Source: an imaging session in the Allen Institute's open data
# A still image, its neural afterimage and a hidden shift in the visual cortex of a novice mouse

Twenty-three seconds into one presentation of motionless stripes, the active neurons in this mouse's visual cortex fell quiet and another set took over. Thirty-three seconds later the active set changed again. By the stimulus record, nothing had changed on the screen. The likeliest explanation is that the eye had moved, and that these cells report, continuously, where light and dark fall on the retina.

That fits the rest of the hour. Hundreds of neurons stayed active for as long as their preferred stripes remained. When the stripes went, the population kept a faint negative of them for up to 20 seconds, the longest delay examined. The mouse, at the first stage of learning a task, showed no sign of using any of this.

## The circuit and the experiment

Primary visual cortex receives signals from the eye through the thalamus, mainly in layer 4, and relays them to layers 2 and 3, which feed other cortical areas. Layer 1, on top, holds sparse inhibitory neurons among the dendrites of deeper cells. Many cortical neurons prefer edges of one orientation. Those called simple cells also care which side of the edge is bright.

In this 15-week-old male, excitatory and inhibitory neurons alike made the calcium indicator jGCaMP8s, tethered so that it stays mostly in the cell body. The Allen Institute imaged 1,709 cell bodies in eight planes, each 400 µm square, about 9.5 times a second. The planes lay 48 to 319 µm deep, from layer 1 to roughly the top of layer 4. Activity is given as ΔF/F, the percentage rise in fluorescence above baseline.

The screen showed a stationary black-and-white grating that switched directly between vertical and horizontal 244 times (I take the grating labelled zero degrees to be vertical, as is usual). A lick within a second of a switch earned water. Licking early restarted the trial and postponed the switch, so gratings stayed on for a median of 10 seconds and once for 108. Each orientation came in two versions, here called A and B. The published protocol centres a black–white edge on the screen (Groblewski and colleagues, 2020), so I take each version to be the photographic negative of the other.

The mouse had not mastered the rule. It answered 26% of real switches and 28% of sham ones, in which nothing changed. It licked about every four seconds and alternated between rest and slow, halting walking. All the measurements below come from this one animal on this one day.

## 1. Tuned cells hold a still image with almost no fading

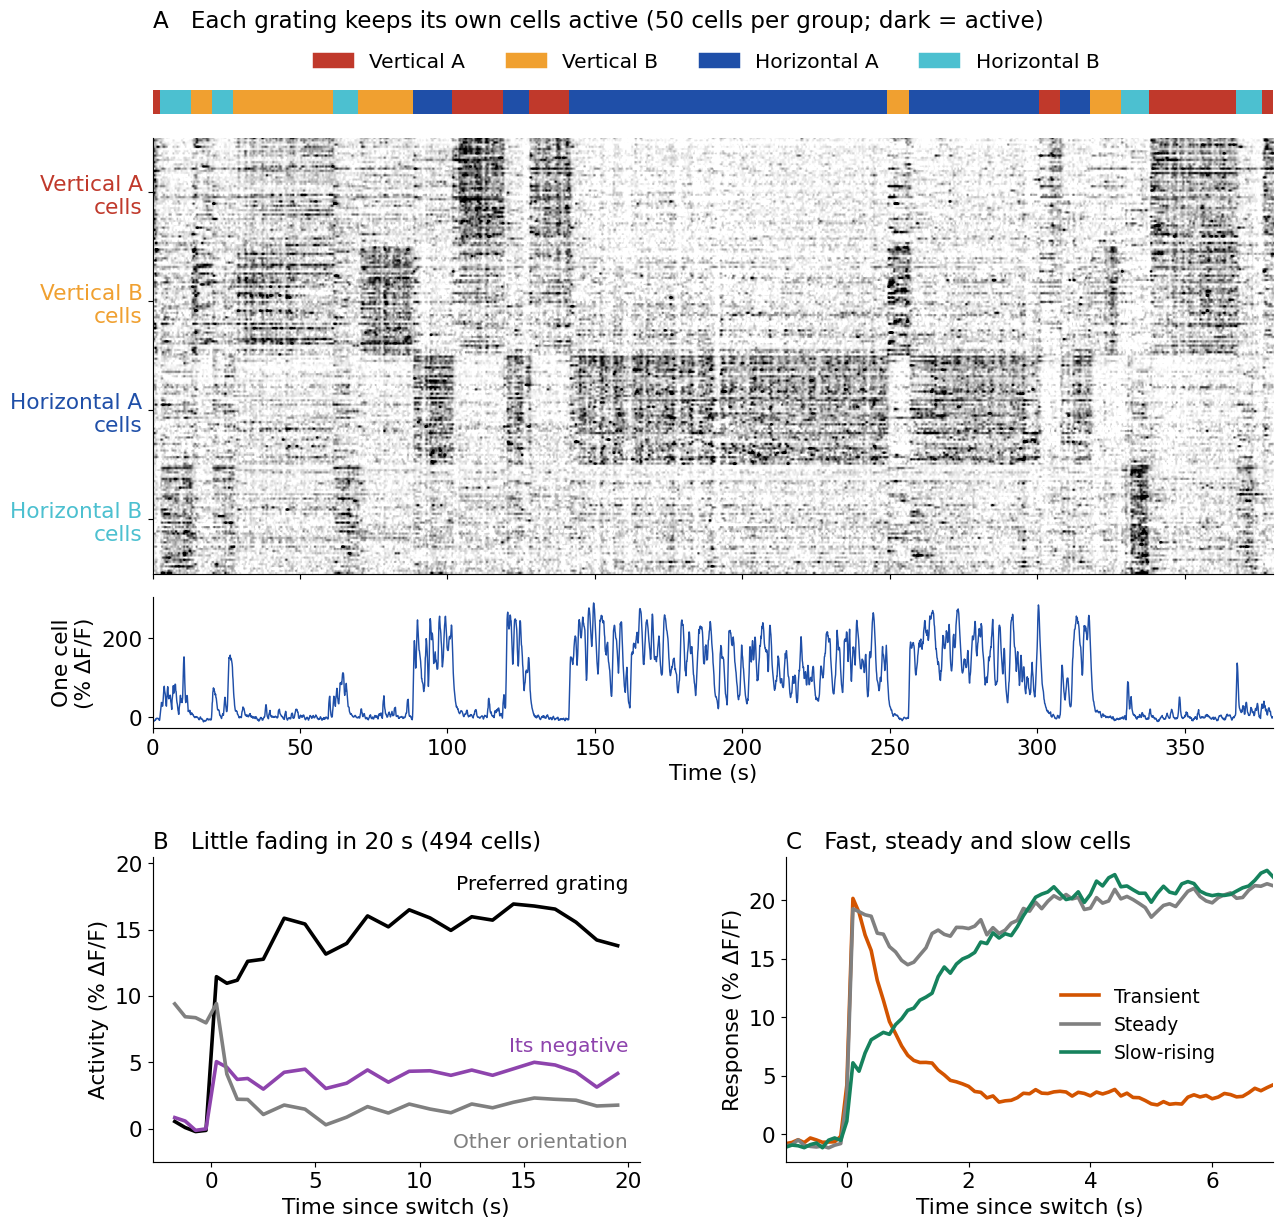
Each of the four gratings had its own group of active cells (panel A). In 28% of all neurons, the grating on the screen explained more than a fifth of the variation in activity 3 to 7 seconds after a switch. No cell reached that level when activity and gratings were misaligned in time.

These cells cared about the position of the stripes as well as their angle. A set of 494 tuned cells, picked for this late activity on short presentations, averaged 14.6% ΔF/F on long presentations of their preferred grating. They gave only 3.8% to its negative and 1.1% to the other orientation (panel B). Cells with opposite preferences were intermingled: neighbours within 50 µm preferred the same version only 52 to 53% of the time.

Their average signal hardly faded. At 16 to 20 seconds, the margin between the preferred grating and the other orientation was 97% of its value at 3 to 7 seconds (95% interval, 88 to 106%). The population identified which of the four gratings was showing on 96% of held-out presentations, and was still right on 18 of the 19 that lasted half a minute. Movement strengthened the signal but was not required. The margin was 14.5 percentage points during walking and 10.2 when the mouse neither stepped nor licked.

The most extreme neuron, 126 µm deep, averaged 164% ΔF/F for one horizontal grating, 25% for its negative and 3% or less for the vertical ones. It stayed active throughout the 108-second presentation, sagging from about 200% to 135% (trace in panel A).

Such cells behave like simple cells with a maintained drive. The drive probably comes from sustained retinal and thalamic responses, perhaps refreshed by tiny eye movements. The cortex does not seem to be holding the pattern by itself, because the activity collapses within about a second of the grating's removal, although a new grating always took its place.

## 2. Fast cells announce a grating, and steady and slow cells carry it on

Sustained activity is only part of the response (panel C above). Of 441 strongly responding neurons, 58% were transient, with a late response less than half their initial one. They peaked within 0.2 seconds and had fallen by half at 0.7 seconds. Another 27% were steady. The last 15% rose slowly, more than doubling their response and taking about 3 seconds to approach a plateau, or about 2 during walking. These are divisions of a continuum, but a cell's place on it was highly repeatable (correlation 0.95 between separate sets of presentations).

Sluggish calcium clearance is an unlikely cause of the slow rise, because the same cells lost half their signal within 0.3 seconds when the grating ended. They also rose on presentations without licking. One cell at 155 µm ignored its preferred grating for two full seconds, then climbed to about 25% ΔF/F by the eighth second. An experiment with brief flashes would have called it unresponsive.

The mixture varied with depth. Between 85 and 202 µm, 70% of strong responders were transient and 10% slow. Between 242 and 319 µm, 38% were transient and 23% slow. The gradient was weaker among the cells with the clearest signals, so imaging quality may contribute to it.

Other work has found that some pyramidal cells in this area weaken during a maintained stimulus while others strengthen. The outcome depends on the balance of input from parvalbumin and somatostatin interneurons (Heintz and colleagues, 2022). The slow cells here may be escaping gradually from inhibition recruited by the switch, although interneuron types could not be identified.

## 3. A vanishing grating leaves its negative behind

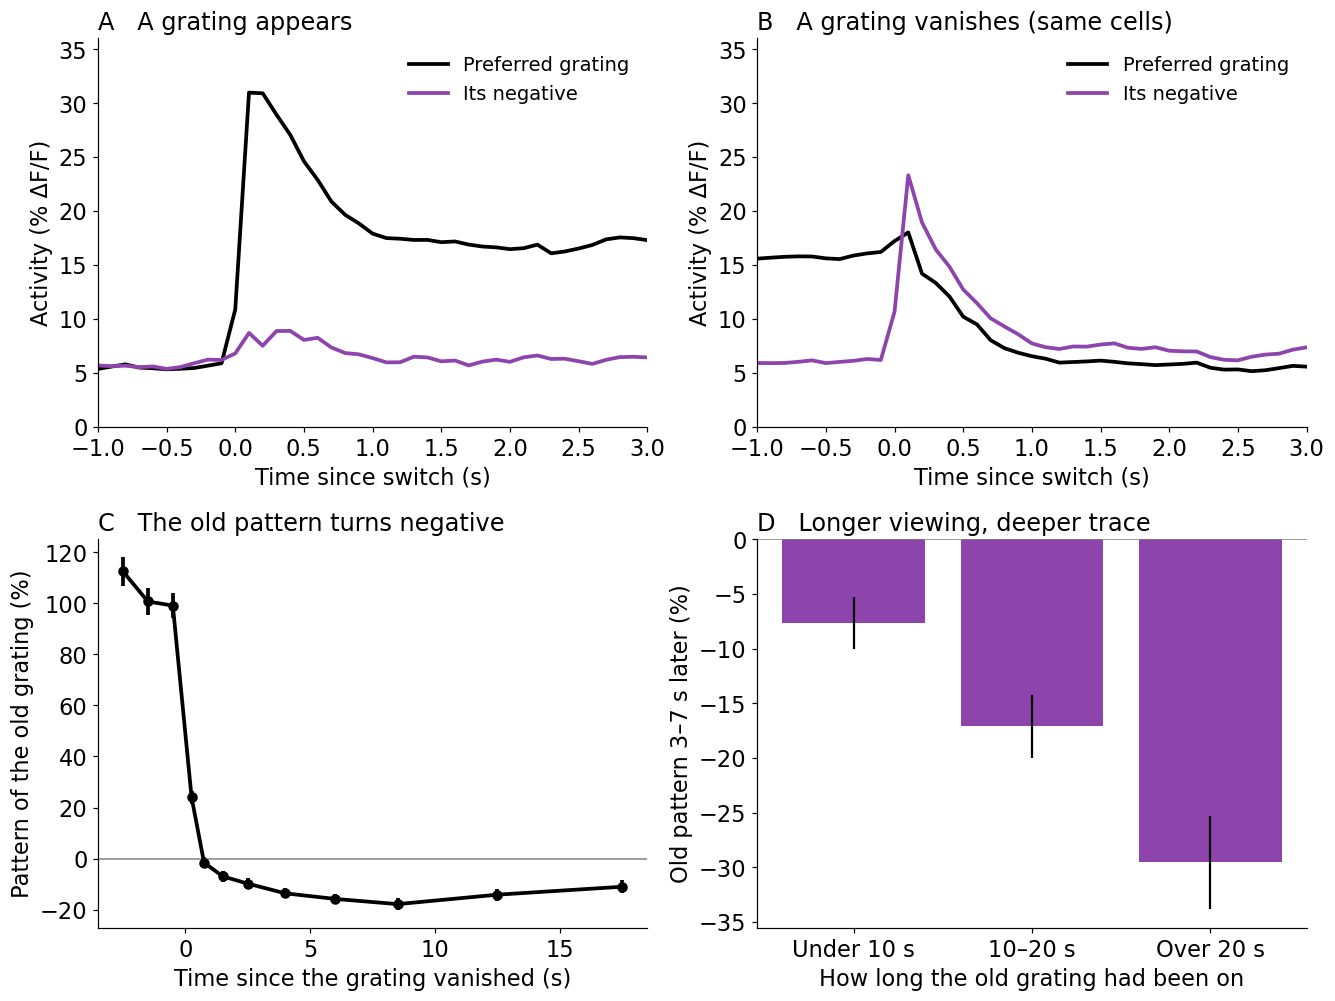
Every switch removes one grating as it adds another, and cells responded to both events. In 231 neurons the onset response clearly depended on which version appeared. They rose by 24 percentage points when their preferred grating arrived and by 3 when its negative did (panel A). At removal the order reversed. They rose by 12 points when the negative vanished and fell by 2 when their preferred grating vanished (panel B). Despite starting lower on average, 73% of these cells were more active in the half second after losing the negative than after losing their preferred grating. One neuron at 202 µm rose by only 5 points when a particular horizontal grating appeared and by 84 when it left.

This is what a cell sensitive to local changes in light should do. Removing a dark bar brightens that part of the retina, much as adding a light bar does. The burst at a switch therefore describes the difference between two pictures.

The surprise was how long the reversal lasted. Among 601 cells whose sustained activity distinguished a grating from its negative, the old pattern inverted after about a second (panel C). At 3 to 7 seconds the inverted pattern had 15% of the original strength. At 15 to 20 seconds, in the 43 presentations that ran so long, it still had 11%. All this time a full grating of the other orientation was on the screen.

The trace was small, under 2% ΔF/F, but widely shared. Several seconds after a switch, the population revealed which version had come before on 89% of occasions for horizontal gratings and 75% for vertical ones, against a chance level of 50%. The trace was also present in the raw fluorescence, so it is not a product of baseline correction.

Longer viewing left a deeper trace: 8% after less than 10 seconds and 30% after more than 20 (panel D). Walking did not account for this. With each doubling of viewing time, the previously active cells were roughly half a point lower and the cells preferring the negative roughly half a point higher. Fatigue of the active cells alone would not raise their opposites.

This resembles a negative afterimage. My guess is that patches of retina or thalamus adapt to the bars lying on them and then bias the response to the next picture. Release from mutual inhibition in cortex could do the same. Either way, something adapts over tens of seconds even while the sustained cortical signal looks flat. Whether the mouse sees the afterimage is unknown.

## 4. The active group can jump while the screen stays still

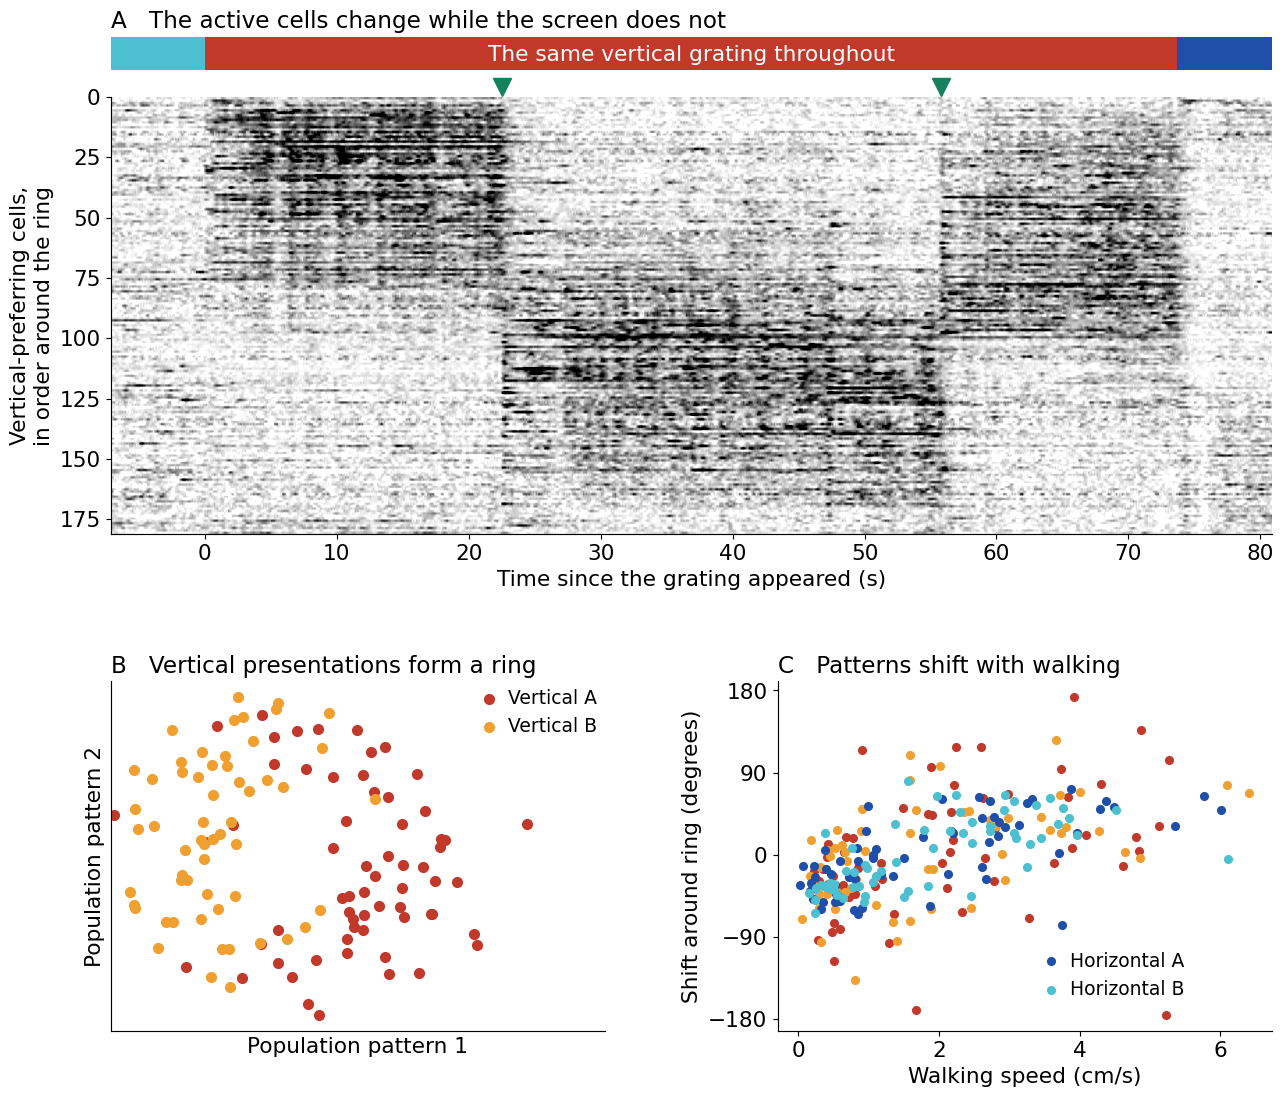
The same grating did not always recruit the same cells. Population responses to vertical stripes lay around a ring, with version A on one side, version B on the other and intermediate patterns between (panel B). A ring is the shape expected when stripes slide across simple cells, because a slide of one full cycle restores the starting pattern. On this scale, 180 degrees turns a grating into its negative. Responses to horizontal stripes covered only two opposite arcs of their own ring.

Usually the population stayed near one place on the ring during a presentation. Occasionally it jumped (arrowheads in panel A). Ten jumps exceeded 80 degrees. All ten occurred in the 15 minutes of vertical stripes that lay well clear of any switch, and none in the corresponding 16.5 minutes of horizontal stripes, which had only smaller shifts.

Jumps detected in four planes appeared in the other four as well, and were mostly complete in 0.2 seconds. Each brought a brief burst in the transient cells, and each came while the wheel was moving, as it was about 60% of the time. Brain motion is a poor explanation, since the lasting change fell mainly on vertical-preferring cells and largely spared the horizontal-preferring cells among them.

An unrecorded change on the screen is also unlikely. The published protocol picks the stripes' position afresh on each trial, and three jumps, including the first in panel A, fell within 0.2 seconds of a trial restart. But some 250 restarts during vertical stripes typically moved the pattern no more than other moments did, and no jump coincided with a sham switch.

Position on the ring also shifted with walking speed (panel C; rank correlation 0.51 for vertical gratings and 0.69 for horizontal). It outlasted the picture, too. The displacement at the end of one grating predicted the displacement early in the next (0.59, or 0.33 after allowing for walking and time in the session). For a typical tuned cell, grating identity predicted about 26% of the variation between presentations. Adding walking speed raised this to 32%. Adding ring position instead, taken from cells in other planes, raised it to 38%.

Head-fixed mice are known to make rapid, mostly horizontal eye movements, tied to attempts to turn the head (Meyer and colleagues, 2020). A horizontal eye movement carries vertical stripes across the retina but slides horizontal stripes along their own length. That would explain the speed of the jumps, their orientation bias and the burst that accompanies them.

No eye recording was available, so this remains an inference. Purely horizontal movements also cannot explain why the horizontal patterns shifted with walking, or why a displacement carried over from one orientation to the other. That requires a vertical or rotational change in eye position, or an effect of arousal that differs from cell to cell.

## 5. Orientation preference is stable, but stripe preference follows behaviour

Of 394 cells that were well tuned in the first half hour, 97% preferred the same orientation in the second, and 84% preferred the very same grating. Comparing interleaved presentations, which removes the passage of time, gave 99% and 94%.

Behavioural state mattered more than time. Of 373 cells tuned at rest, 93% kept their orientation during walking, but only 72% kept the same grating. Most of the apparent changes were therefore swaps between a grating and its negative. A displaced retinal image would produce such swaps without altering any synapse, so the modest change across the hour is not good evidence of learning.

## 6. The mouse's own movements raise average activity as much as a switch does

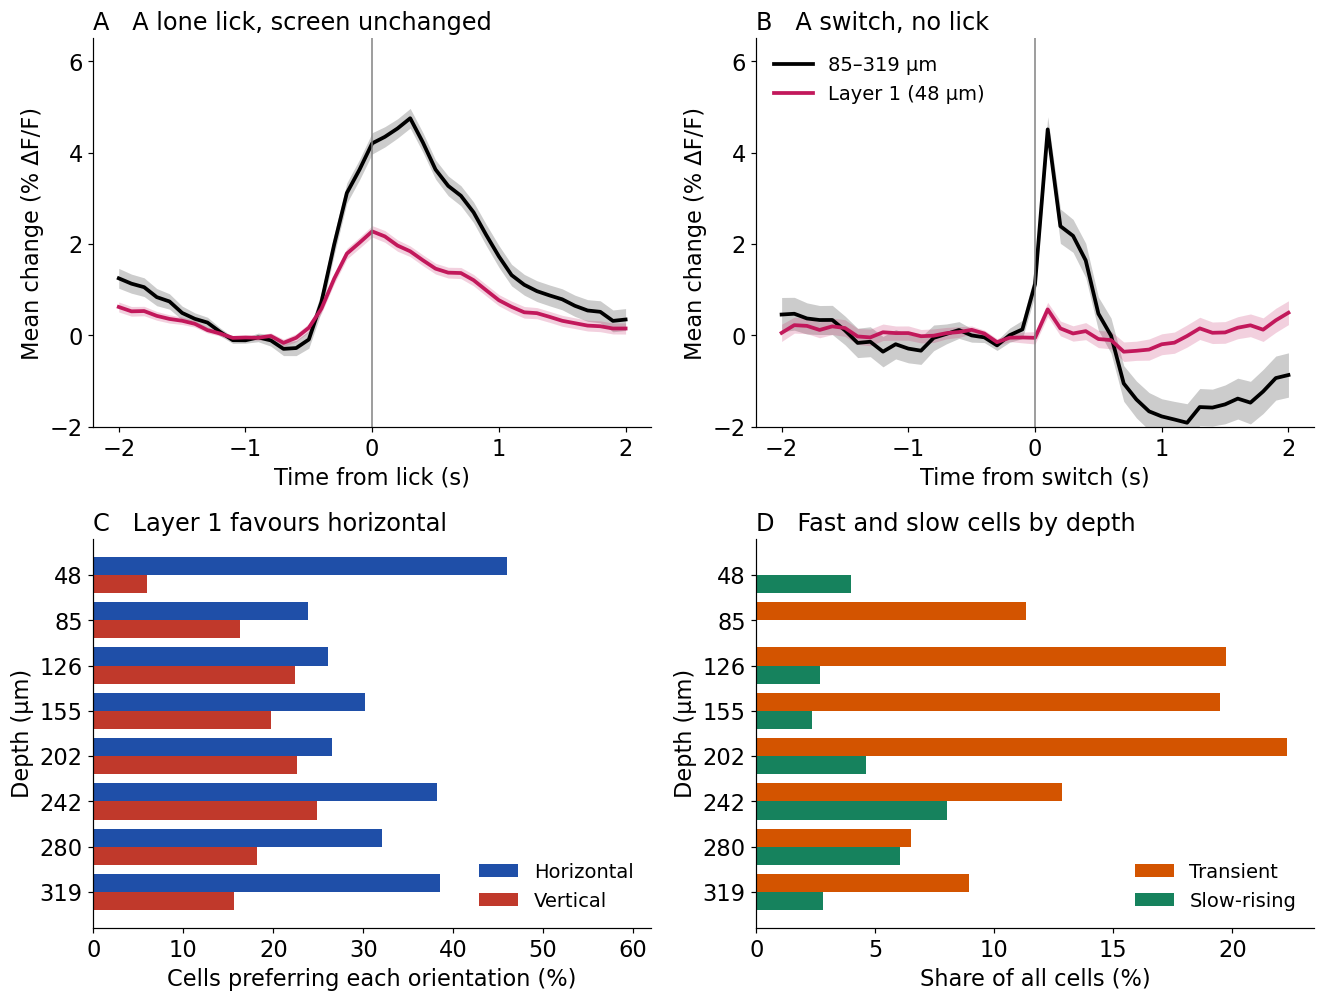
Around 385 isolated licks made while the screen was unchanged, mean activity below layer 1 climbed from a preceding lull by about 4.8 percentage points (panel A). A switch with no lick produced a peak of 4.5 points, and a much briefer one (panel B). The lick-related rise was half complete about 0.3 seconds before the tongue reached the spout. It involved 86% of all cells, or 52% after the surrounding glow was subtracted in full. Almost none decreased.

Licks usually came with steps, and 24 steps without a lick produced a similar rise. The signal therefore probably reflects movement or arousal in general. Part of it depended on the picture: tuned cells gained 8.5 points when their preferred grating was showing and 3.7 under the other orientation. Cells that were already driven gained most, as expected if neuromodulation or disinhibition raises cortical gain, or if small eye movements refresh the image.

The missed switches were not failures of this circuit to register them. Within half a second, the pattern of active cells signalled a change on 98% of the 175 switches that went unrewarded, and identified the new grating among the four on 94%. It signalled a change falsely at only 2% of isolated licks or other moments without a switch. Transient cells responded slightly more before rewarded licks (26 against 23 points), but the difference was no longer reliable once the quickest licks were set aside.

What the mouse lacks at this stage is probably a link from these cells to licking. Total activity would be a poor cue for that link, because the animal's own movements keep raising it. The identity of the active cells is a nearly perfect one.

## 7. Layer 1 barely marks the switch, then favours horizontal stripes

The 50 cells at 48 µm behaved differently. None was a strong transient responder (panel D above). Over the first half second of a switch without licking they rose by only 0.2 points, against 2.4 in deeper cells. They were not simply unresponsive, since they rose by 2.0 points around a lick.

They did register the picture, slowly and with a shared bias. Twenty-three preferred horizontal stripes and only three preferred vertical (panel C). Deeper cells leaned the same way far less, 508 to 340, although the ratio reached about 2.5 to 1 at 319 µm. The preference of those 23 cells was small, 2.7 points on average. It emerged about 0.6 seconds after a switch, compared with 0.3 seconds in deeper horizontal-preferring cells.

The bias appeared in both halves of the session and survived allowance for walking and licking. It was absent from the tissue surrounding the cells, which argues against stray screen light or leakage from the 319 µm plane, imaged at the same instant.

Neurons at this depth are almost all inhibitory. In auditory cortex, the main layer 1 type delivers prolonged inhibition to the distant dendrites of pyramidal cells (Abs and colleagues, 2018). One guess is that these cells pool a slow, horizontally biased input and adjust the dendrites below according to the standing scene and the animal's movements. With 50 cells in one field, and only two orientations, this is the finding that most needs repeating.

## What this cortex offers a learner

Before the mouse can do the task, this patch of cortex already signals that the picture has changed, what it is now and what it was before. The signals are tied closely to the position of individual stripes, so the same screen can recruit quite different neurons from one moment to the next. A downstream circuit that listened only for a burst, or for any turnover of active cells, would be misled by licks, steps and probable eye movements. One that pooled cells of the same orientation across all stripe positions would have a dependable answer. Whether training builds such a readout is a question for this animal's later sessions.

